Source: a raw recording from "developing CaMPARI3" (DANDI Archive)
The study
CaMPARI is a fluorescent calcium sensor that violet light converts permanently from green to red while calcium is high. It also dims reversibly on binding calcium, opposite in sign to GCaMP. To develop CaMPARI3, CaMPARI1 and candidate variants were expressed in mice and compared by two-photon imaging of visual cortex.

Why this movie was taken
It is one of many recordings made to compare variants; nobody chose it as a figure. A living P60 mouse expresses CaMPARI1 variant 17 from a retro-orbitally injected PHP.N-capsid virus. Imaging is at 950 nm, 160 µm deep by the recording's name, during visual stimulation of unstored type and timing. Left: fluorescence (active neurons get darker). Right: same area, fall below each pixel's 85th percentile in this clip, in noise units (1 black, 10 white), so dimming is white. The clip covers 59.6 s, 150 frames, about 0.4 s apart, 12 raw frames averaged each. It is a smoothed 172x172 px crop of a 512x512 field, placed using the authors' traces, so not a random sample. No motion or bleaching correction; faint flickering mottle is noise, and movement, bleaching, stray light or vessel shadows can also show. Scale not recorded; orientation may be rotated or mirrored.

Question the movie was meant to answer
Does this variant's fluorescence change in visual cortex during visual stimulation, and if so where, when and in which direction?

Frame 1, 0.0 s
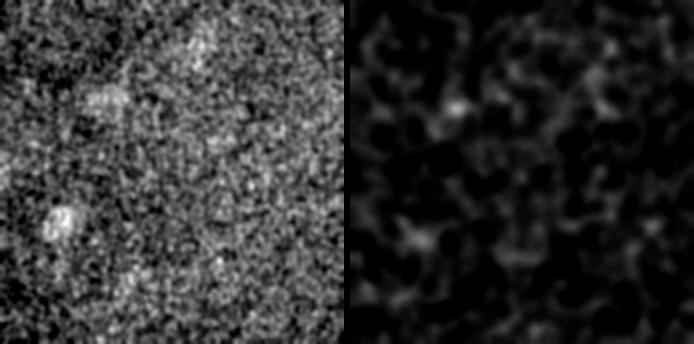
Layer 2/3 neurons of mouse visual cortex, the likely population 160 µm down, are carrying CaMPARI1 variant 17, delivered by a virus injected into the blood whose capsid is built to cross into the brain. When visually driven synaptic input makes such a neuron spike, voltage-gated channels let calcium into its soma and dendrites. Calcium-bound calmodulin in the sensor then changes the chromophore's surroundings and dims it, so firing should appear as a loss of light that recovers as calcium is pumped out. The permanent violet conversion is a separate reaction, and nothing here indicates that it is being used. The test is whether visual stimulation produces such reversible dips, and in which cells.

At the start, a few somata stand out from a diffuse background, probably unresolved dendrites and axons: a compact bright one at lower left, broader, fainter ones at upper left and upper centre, and perhaps another at the left edge. Brightness mixes expression, focus and calcium, so the brightest cell is not necessarily the quietest. The dimming map shows weak patches on the upper-left cell and beside the lower-left one. These could be modest calcium elevation, but noise or slight tissue movement could explain them, so no cell is yet clearly active.

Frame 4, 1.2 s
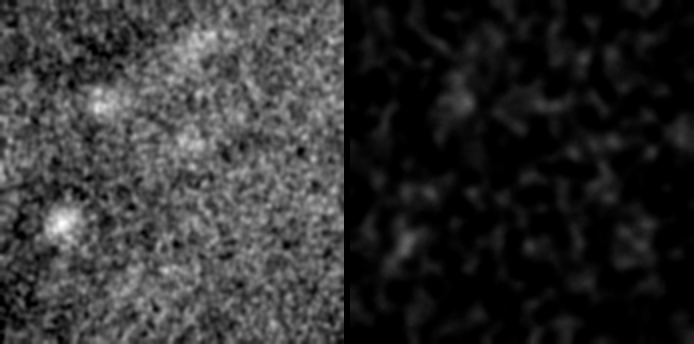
The upper-left neuron sits in a dim state through this first second, as it would if its calcium were raised, although no change yet shows that calcium is the cause. Its soma stands only faintly above the neuropil, and the dimming patch over it persists while others thin. The map compares each point with its own bright level in this clip, so the soma is well below that level, by roughly a third of its usual excess over the surrounding tissue. A small displacement or focus drift could look the same.

The lower-left soma stays bright, but dimming also lies along its lower edge, which suits a slight shift better than calcium filling the soma. The neuropil brightens slightly everywhere, and most scattered patches fade inside and outside cells alike. That argues for settling noise, probably because the smoothing has fewer frames to average at the start, rather than many cells clearing calcium together. A faint spot near the centre may be another dim soma, now easier to make out.

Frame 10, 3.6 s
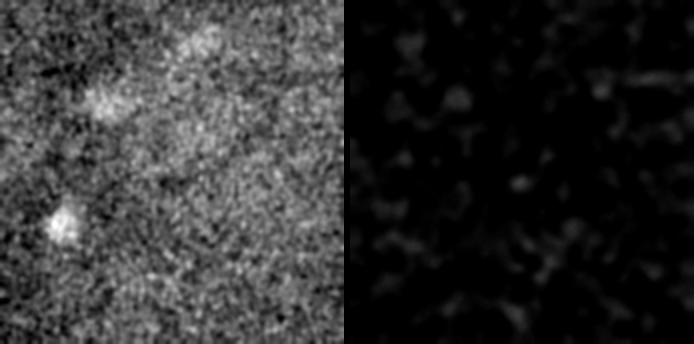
The upper-left neuron dims a little further and then starts to brighten, as it would if calcium from earlier spiking were now being pumped out. The dimming patch over its soma strengthens until 2.4 s, when the cell's excess over the neuropil is about 40% below its bright level, and fades quickly by 3.6 s.

The lower-left neuron moves with it, which makes calcium less certain. Its soma is also dimmest at 2.4 s, mainly along the lower edge, and brightens over the next second. Two separate cells easing back together, one of them mostly at its rim, fits tissue settling or a focus change at least as well as firing, though shared input cannot be excluded.

The central spot proposed earlier as a dim soma has melted into the neuropil. The dimming map shows no matching dip there, so its identity as a cell is now doubtful.

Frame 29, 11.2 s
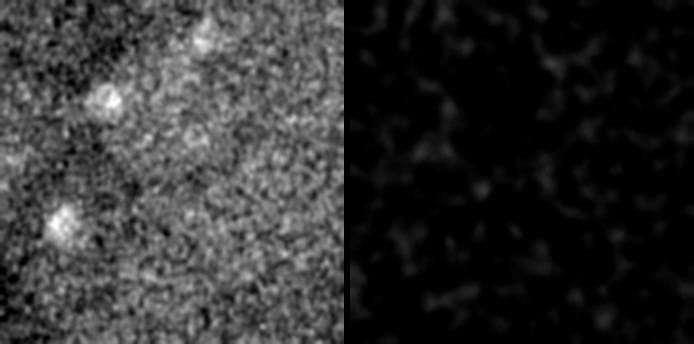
The upper-left neuron recovers from its dim start and then dims again, possibly two falls in calcium-free sensor separated by clearance. Its soma brightens steadily from 3.6 s to a peak at 6.0 s, when its excess over the neuropil is nearly twice that at 2.4 s. It then loses about a third of that excess by 8.8 s and regains most of it by 10.0 to 11.2 s. Spiking that raises calcium, followed by pumping, could produce this sequence.

Neither swing belongs to that cell alone. The lower-left soma also brightens to about 6 s and fades at 8.8 s, losing nearly a fifth of its excess, and weak dimming appears across the neuropil. A focus change or a shared change in collected light could therefore contribute, although the upper-left cell changes about twice as much in proportion. Diffuse neuropil activity cannot be excluded.

A faint round spot recurs near the centre at about 8, 10 and 11 s, which supports a dim soma there. Its return could reflect focus or noise as easily as falling calcium.

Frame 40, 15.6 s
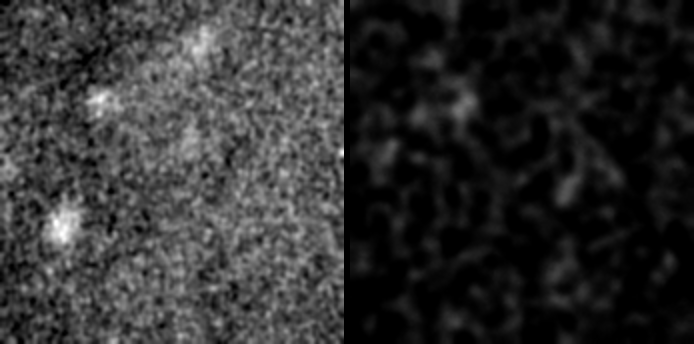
The upper-left neuron gives the best candidate response so far, possibly a calcium rise during spiking. From about 12 to 14 s its soma is bright and the dimming map is almost empty across the tissue, a quiet baseline. The soma then fades by 14.8 s and further by 15.6 s, while the lower-left soma keeps a bright centre. A simple loss of collected light should have dimmed both, so calcium-bound sensor in one cell becomes more plausible than it was at 8.8 s.

It is not yet secure. The loss is strongest on one side of the soma, where calcium would be expected to spread through the whole cell body, so a slight tilt or focus shift could contribute. Weak dimming also spreads through the neuropil, with a patch right of centre. Stimulus-driven calcium in many dendrites and axons could do that, but so could movement, and the stimulus timing is unknown. Whether the soma recovers will help little unless the neuropil behaves differently.

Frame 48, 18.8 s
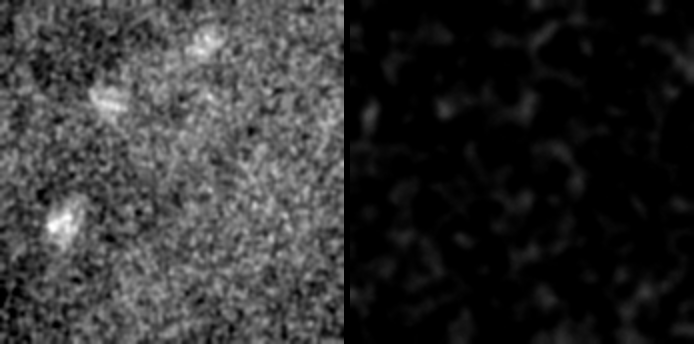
The upper-left neuron reaches the depth of a transient dip and begins to recover, the strongest evidence so far for a spiking-related calcium rise. Dimming that began on one side of its soma at about 14.8 s covers most of the cell body from 16 to 17.6 s, when the soma has lost about 45% of its excess over the surrounding neuropil. Roughly half of that loss has been regained by 18.8 s, though the map keeps only a small remnant. The dip lasts about 4 s at half depth, as calcium entering with several spikes, binding the sensor and being pumped out could do, with sensor kinetics and smoothing also shaping it.

The neuropil and the lower-left soma fade a little over the same period, so some loss is shared across the tissue. It is much too small to explain the upper-left soma: relative to its own surroundings the lower-left one changes by only a few percent, and the upper-centre one stays visible. The dip's spread also weakens the earlier one-sidedness objection, though local movement in depth remains possible. The dip starts about 8 s after the previous fall, but two intervals cannot yet show a rhythm.

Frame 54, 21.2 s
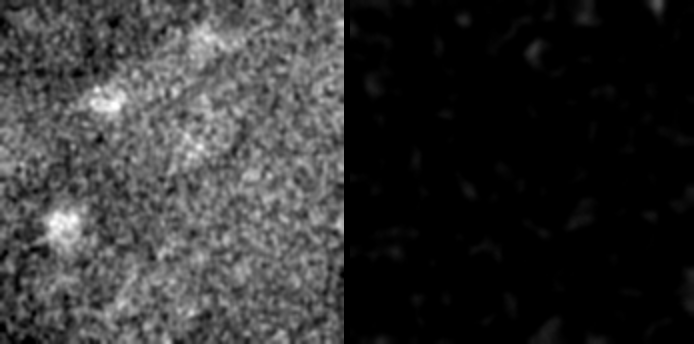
The upper-left neuron continues its recovery, as expected if calcium from its recent event is being cleared and the sensor's calmodulin is releasing it. The last obvious dimming over its soma fades by about 20 s, but the soma gains only slowly after that and at 21.2 s is still slightly short of its level before the dip. A fast first phase and a slow tail could reflect calcium extrusion, sensor release or a little continued spiking. Recovery this far suits reversible calcium binding better than bleaching.

The tail is less specific than the dip's deepest part, because the neuropil brightens over the same seconds. The lower-left soma also becomes rounder and the central spot emerges from 19.6 s, broadening by 21.2 s. That supports a dim cell there, but several structures changing together suggests a small focus shift or a shared change in collected light contributes.

At 21.2 s the upper-centre cell has a faint crescent of dimming along one edge. Calcium should fill the soma, so a slight displacement is more likely than spiking unless the dip spreads.

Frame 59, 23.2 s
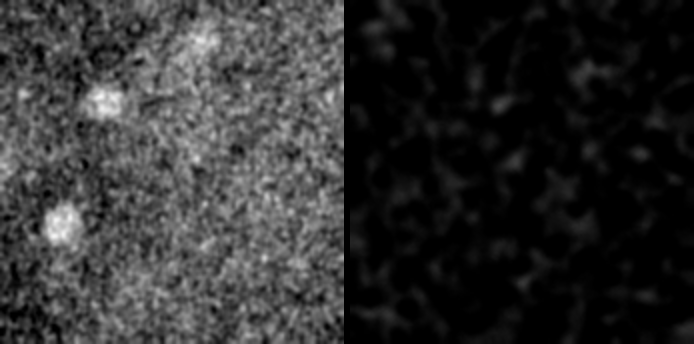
The upper-left neuron completes its recovery by about 22.4 s, with a bright, rounded soma, so its earlier event was not the start of sustained firing. On the upper-centre cell, the crescent fades by about 22.0 s without filling the soma, which supports slight displacement or noise over spiking.

The new change reaches the whole field. After a nearly empty map until 22.4 s, weak dimming appears at 22.8 s and spreads as a patchy mesh by 23.2 s. The fall is coherent across the tissue, so it is not random noise, and both bright somata lose light with the neuropil, in rough proportion. That fits something shared: calcium rising in many dendrites and axons, blood vessels dilating and absorbing more light, or less stray or collected light. In mouse visual cortex, gratings can dim even calcium-insensitive GFP through vessel dilation [PMC12119086], so diffuse dimming alone cannot be read as neural calcium. The upper-left soma has so far fallen little beyond this shared change.

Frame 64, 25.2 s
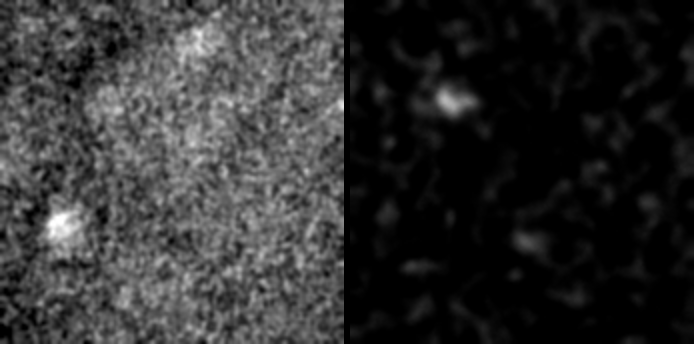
The upper-left neuron enters a second strong dip, deeper than the one near 17 s, and this is now the best evidence for calcium rising in one cell during spiking. Its soma begins to fade by 23.2 to 23.6 s, dimming covers it by 24.4 s, and by 25.2 s the cell body almost merges with the neuropil, having lost over half its excess over the surroundings. A fall over about 2 s could reflect calcium building through repeated spikes, although slow sensor kinetics and smoothing would also stretch it.

The lower-left soma keeps its brightness relative to its surroundings and the upper-centre cell stays visible, so a general loss of light does not explain the dip. The lower-left soma does become more compact, so a local focus change could contribute; recovery is still to be seen.

The neuropil's field-wide dimming partly lifts by 24.4 s while the soma is still falling, which separates the two. A weaker patch below centre grows from 24.8 s with no clear soma there, and remains unexplained. Falls beginning near 6, 14 and 23 s are spaced by 8 to 9 s, so a repeated stimulus becomes worth considering.

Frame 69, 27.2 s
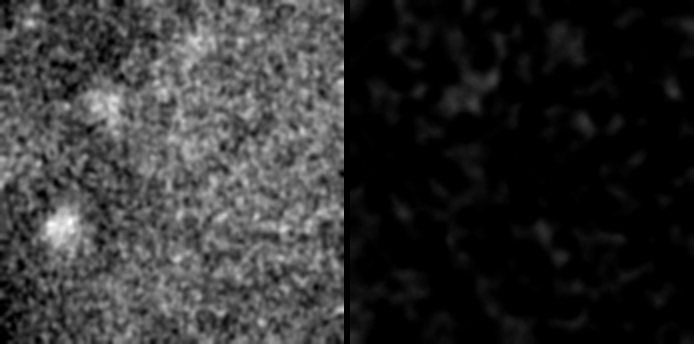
The upper-left neuron recovers from its deepest dip, as expected if spiking has slowed or stopped, calcium is being pumped out and the sensor's calmodulin is releasing it. The soma is dimmest at 25.6 s, with about 57% of its excess over the neuropil lost, and regains a little over half of that loss by 27.2 s, when a faint patch remains on the map. The dip lasts about 3 s at half depth, somewhat shorter than the one near 17 s. Two strong reversible dips in the same soma argue against bleaching and make chance noise unlikely, and the lower-left soma barely changes relative to its surroundings.

Movement in depth is not excluded: the upper-centre cell fades, with faint dimming nearby, just as the upper-left one brightens. A slight tilt or focus shift could produce that exchange, although weak calcium entry there is possible. Sideways movement of the tissue is well under a soma's width and cannot account for a loss this large. The patch below centre disperses without outlining a soma. The two strong dips began between 8 and 9 s apart.

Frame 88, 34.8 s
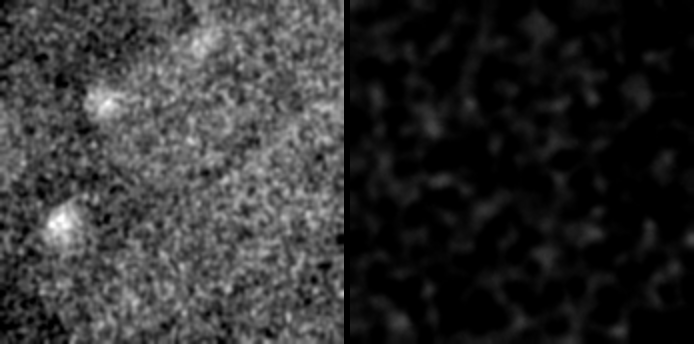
The upper-left neuron completes its recovery and then dips again, probably another calcium rise. Its soma is bright and almost free of dimming at 29.2 to 30.4 s, as expected once calcium is cleared and the sensor has released it. It falls from about 30.4 s, loses 37% of its excess over the neuropil by 32.0 s, and climbs back only partly by 34.4 s. This is shallower than the dips near 17 and 25.6 s but of the same order. The lower-left soma shows no loss relative to its surroundings and the upper-centre one grows brighter, so the extra fall belongs to the upper-left cell, although the neuropil dims as well.

The fall comes on time for a rhythm of about 8 s, after those beginning near 6, 14 and 23 s. In a related CaMPARI study each trial was 4 s of drifting grating and 4 s of grey screen [PMC9871923]. Trials like that would give this spacing, so a visual drive is now plausible, though the timing used here is not stored.

By 34.8 s the soma is fading once more, with dimming beside it and a weak mesh across the tissue. The upper-centre cell's return by 28.4 s makes its earlier fade reversible, without separating calcium from focus.

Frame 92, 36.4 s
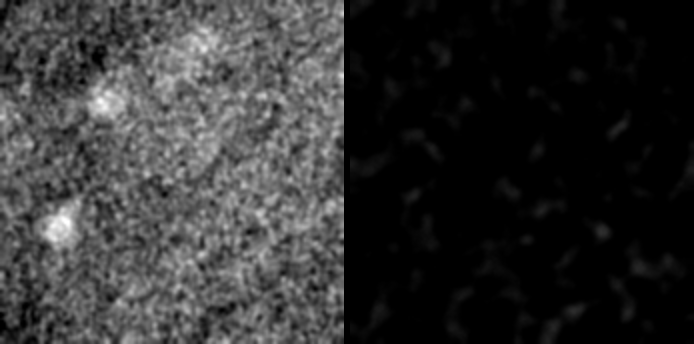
The upper-left neuron makes a further brief dip before fully recovering from the last, possibly calcium from renewed spiking. Dimming that lay beside its soma at 34.8 s moves onto the cell body by 35.6 s, when the soma stands about as low as it did near 32 s. It lifts quickly, and by 36.4 s the patch is gone and the core is returning. This dip comes only about 4 s after the previous one began to fall, so it does not fit the spacing of about 8 s; a spontaneous burst or a response to a stimulus ending are possibilities.

Movement still competes with calcium, because a patch sliding onto a soma suits a small shift, and the neuropil dims and clears over the same second. The lower-left soma shows no dip matching this one, but by 36.4 s it has a short extension, possibly the base of a dendrite, which suggests a slightly different focal plane.

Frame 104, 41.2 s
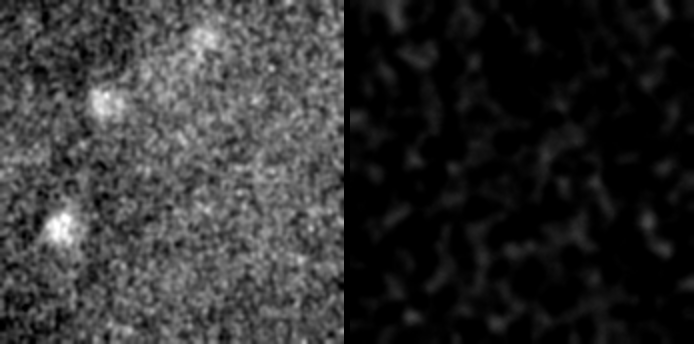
The upper-left neuron returns to a bright baseline, as expected once somatic calcium is low and the sensor's calmodulin is free. Its soma is brightest from 37.2 to 38.0 s with no dimming over it. It then softens only slightly around 39.6 to 40.0 s, so where the spacing of about 8 s would have placed another strong dip, none appears. A neuron driven by several stimuli often answers some and skips others, but a missed response cannot be assigned without the stimulus record. By 41.2 s the soma begins to fade again as a weak mesh spreads through the neuropil.

The upper-centre cell fades most at 36.8 to 37.6 s, just as the upper-left soma brightens, then returns by about 39 s. It fades more briefly at 40.4 s and reappears by 41.2 s. Opposite changes in neighbouring cells suit a slight tilt or focus change, although its own calcium could contribute.

The lower-left soma also shows no calcium dip, but its short extension persists at 37.2 s and gives way to a rounder, filled core by 38.0 s. Focus probably explains this.

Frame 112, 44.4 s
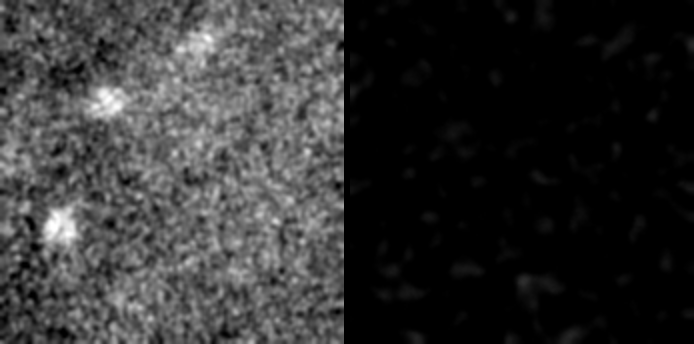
The upper-left neuron shows a shallow dip, possibly calcium from a few spikes, and much weaker than its dips near 17 and 25.6 s. Its soma has faded by 41.6 s and stays about a fifth below its previous excess over the neuropil until 43.2 s, with a weak patch along one flank reaching the cell body. By 44.0 s the patch is nearly gone, and the soma is bright again at 44.4 s. Calcium should fill the soma rather than favour one side, so the flank pattern is against it.

A shared change is at least as likely. The neuropil dims from 41.2 s, stays low through 43.2 s and recovers with the soma, and the lower-left soma loses a little light too. The upper-centre cell is compact and bright while the upper-left one is dim, then spreads without losing light as the other recovers, which suggests a small focus change. Diffuse synaptic activity across the neuropil is also possible, but it cannot be told from vessel dilation or less collected light.

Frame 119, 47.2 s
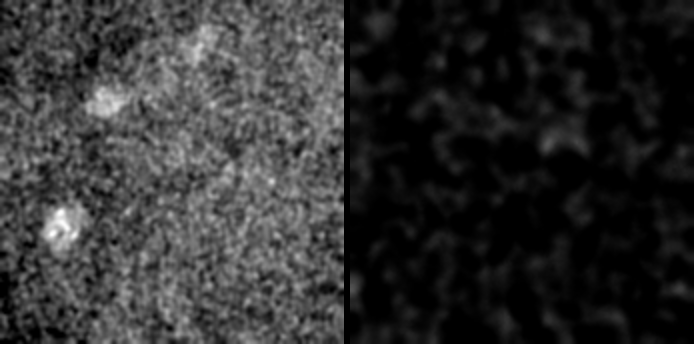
The upper-left neuron holds its bright baseline to 46.4 s and then starts to dim with the tissue around it. Through most of this interval its soma is bright and the map is almost empty, consistent with low somatic calcium. From 46.8 s a weak mesh appears across the neuropil and strengthens by 47.2 s, with its clearest patch right of centre. The upper-left soma flattens, and by 47.2 s has lost about a fifth of its excess over the surroundings. The upper-centre cell and the patch at the tissue's left edge fade in the same second.

This fall begins about 8 s after the bright peak near 38 s, in step with most of the earlier ones. Shared synaptic input raising calcium in many dendrites and axons could dim so much tissue together, but stimulus-linked vessel dilation or a change in collected light would do so too. A focus shift also contributes, because the lower-left soma broadens and turns ring-like over the same frames while staying bright. The ring could be a slice through cytoplasm around a sensor-poor nucleus.

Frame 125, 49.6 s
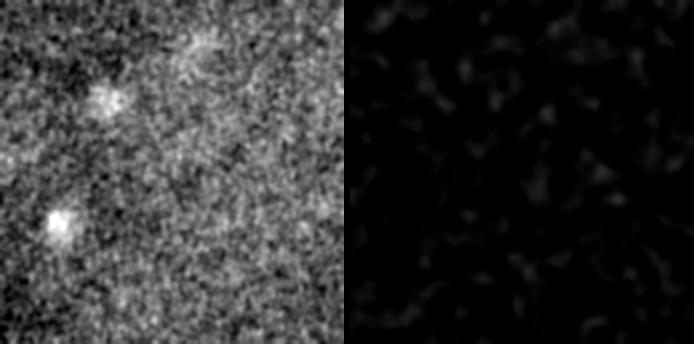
The upper-left neuron completes a reversible dip, probably in part calcium from renewed spiking that is then pumped out. Dimming covers the cell body by 47.6 s and is deepest at 48.0 s, when the soma has lost about a third of its excess over the neuropil, close to the dip near 32 s though less than at 17 or 25.6 s. It thins by 48.8 s, and the soma is bright and rounded again by 49.6 s. The lower-left soma changes hardly at all relative to its surroundings, and the patch covers most of the upper-left cell body, which favours calcium.

A shared change accounts for some of it. The neuropil and the upper-centre cell are dimmest at 47.2 to 47.6 s, slightly before the upper-left soma, and recover first. That order could mean shared input followed by somatic calcium, or a common optical change with a slower cellular signal on top. The lower-left soma stays ring-like to about 48.4 s and then shows a filled core, so focus also moves a little.

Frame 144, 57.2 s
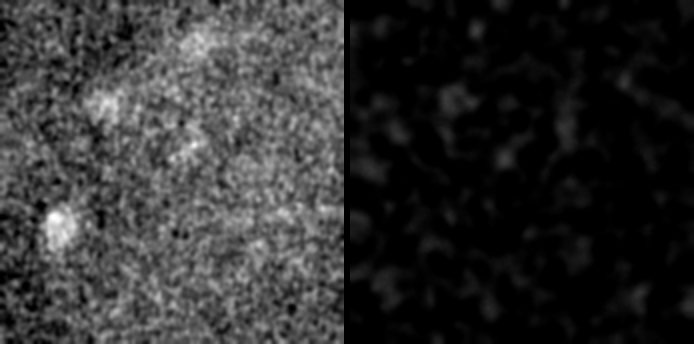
The upper-left neuron enters another strong dip, probably calcium rising with renewed spiking. After a small sag near 51 s its soma brightens slowly to the highest level of any interval so far at 54.0 s, which also argues against steady bleaching. It falls from about 54.4 s, and by 56.4 to 56.8 s has lost nearly half of its excess over the neuropil, with dimming over the cell body that persists at 57.2 s. The loss is similar to the one near 17 s and somewhat less than at 25.6 s.

The fall starts about 8 s after the one near 46.4 s, as most of its predecessors have done, so a regularly repeated stimulus is the simplest explanation of the timing. The neuropil and lower-left soma fade first, reaching their lowest at about 55.2 s. The lower-left soma then recovers by 56.4 s while the upper-left one is still sinking, so the later loss belongs to that cell. A focus shift still contributes: the lower-left soma looks ring-like at 56 to 57 s and the central spot re-emerges at 57.2 s. Full recovery is not yet seen.

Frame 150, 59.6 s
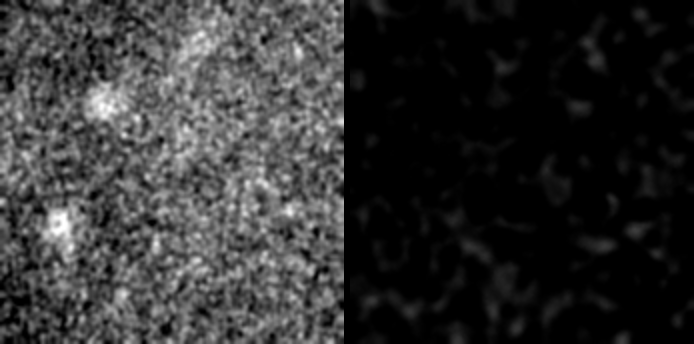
The upper-left neuron recovers from its latest dip, as expected if spiking has eased, calcium is being pumped out and the sensor is releasing it. Recovery pauses at about 58.0 to 58.4 s, with dimming still on the soma, then the patch thins at 58.8 s and is gone by 59.2 s, when the cell body is bright and round again. The event lasts about 4 s at half depth, like the one near 17 s, which strengthens the calcium reading.

Focus change still competes: the upper-centre cell is clear at 58.0 to 58.4 s and grows diffuse as the upper-left one brightens, and the lower-left soma loses a little of its excess. The dark centre of the lower-left soma in the final frame is too brief to interpret, because the smoothing weakens at the clip's end.

Overall, one neuron darkens reversibly, the direction expected for calcium binding, most deeply near 17, 25.6 and 56.6 s and also near 32 and 48 s. Falls begin about every 8 s, with one missing or weak near 40 s. That spacing suits repeated visual trials, but the stimulus record is needed to confirm it. The neuropil shares the rhythm weakly, and its cause is open.

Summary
Layer 2/3 neurons, the probable population at this depth, carry CaMPARI1 variant 17. Spiking should let calcium into the soma, where it binds the sensor's calmodulin and dims its light until calcium is pumped out. Nothing here indicates that violet conversion was used.

The upper-left neuron dims and recovers repeatedly. It starts dim, brightens to a peak at 6.0 s, and then falls again from peaks near 6, 14, 23, 30, 46 and 54 s, reaching lows at 8.8, about 17, 25.6, 32.0, 48.0 and 56.6 s. At these lows it has lost roughly 35, 45, 57, 37, 33 and 47% of its excess over the surrounding neuropil. From its peak near 38 s it falls only slightly, and smaller dips come at 35.6 and about 42 to 43 s. The lower-left soma changes by at most a few percent relative to its surroundings in the dips at 17, 25.6, 32 and 48 s, but shares those at the start and at 8.8 s, which are less secure. The neuropil dims weakly across the whole field, usually just before or with the soma.

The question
Largely answered for one cell. Fluorescence changes, mainly in the upper-left soma, and it falls, the direction expected when this sensor binds calcium. The frames around 17, 25.6 and 56.6 s show it best. The lower-left soma argues against a uniform loss of light, full recovery argues against bleaching, and sideways movement is too small; a local focus change remains possible.

The timing favours a visual cause without proving it. The falls begin on average every 8.0 s, and the surrounding neuropil has its strongest rhythm at the same 8 s. In five comparison recordings, one from this mouse and four from others, the neuropil's 8 s component, though weak in some, reaches its minimum at nearly the same point counted from the recording's start. A related CaMPARI study used 8 directions of 4 s gratings with 4 or 8 s of grey, repeated 5 times [PMC9871923]; with 4 s of grey that would fill 320 s, close to this recording's full length. The stimulus record is still needed. One cell in a crop chosen from the authors' traces cannot show how often, or how strongly, this variant responds across visual cortex.

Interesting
1. The upper-left neuron answers the 8 s rhythm unevenly, from a 57% loss at 25.6 s to almost none near 40 s. If each fall follows a different grating direction, this could be tuning; I am fairly confident of the uneven depths, but not of the cause. Averaging the five presumed repeats of the full recording against the stimulus log would test it.

2. The neuropil darkens by about 2% of its recorded brightness on the same rhythm, coherently across the field. It could be shared synaptic calcium, display light, or vessels dilating and absorbing light: gratings also dim calcium-insensitive GFP in layer 2/3 of visual cortex [PMC12119086]. I am confident of the rhythm and unsure of its source. Repeating the experiment with a calcium-insensitive form of the sensor would separate them.

3. The upper-centre cell often fades as the upper-left one peaks or brightens, near 27, 30 and 37 s, but fades with it near 47 s. The lower-left soma turns ring-like near 47 and 56.5 s, perhaps cytoplasm around a sensor-poor nucleus. Small focus changes are likelier than opposed activity, with moderate confidence. Fast volumetric imaging with a calcium-insensitive marker would show whether any dip depends on the focal plane.

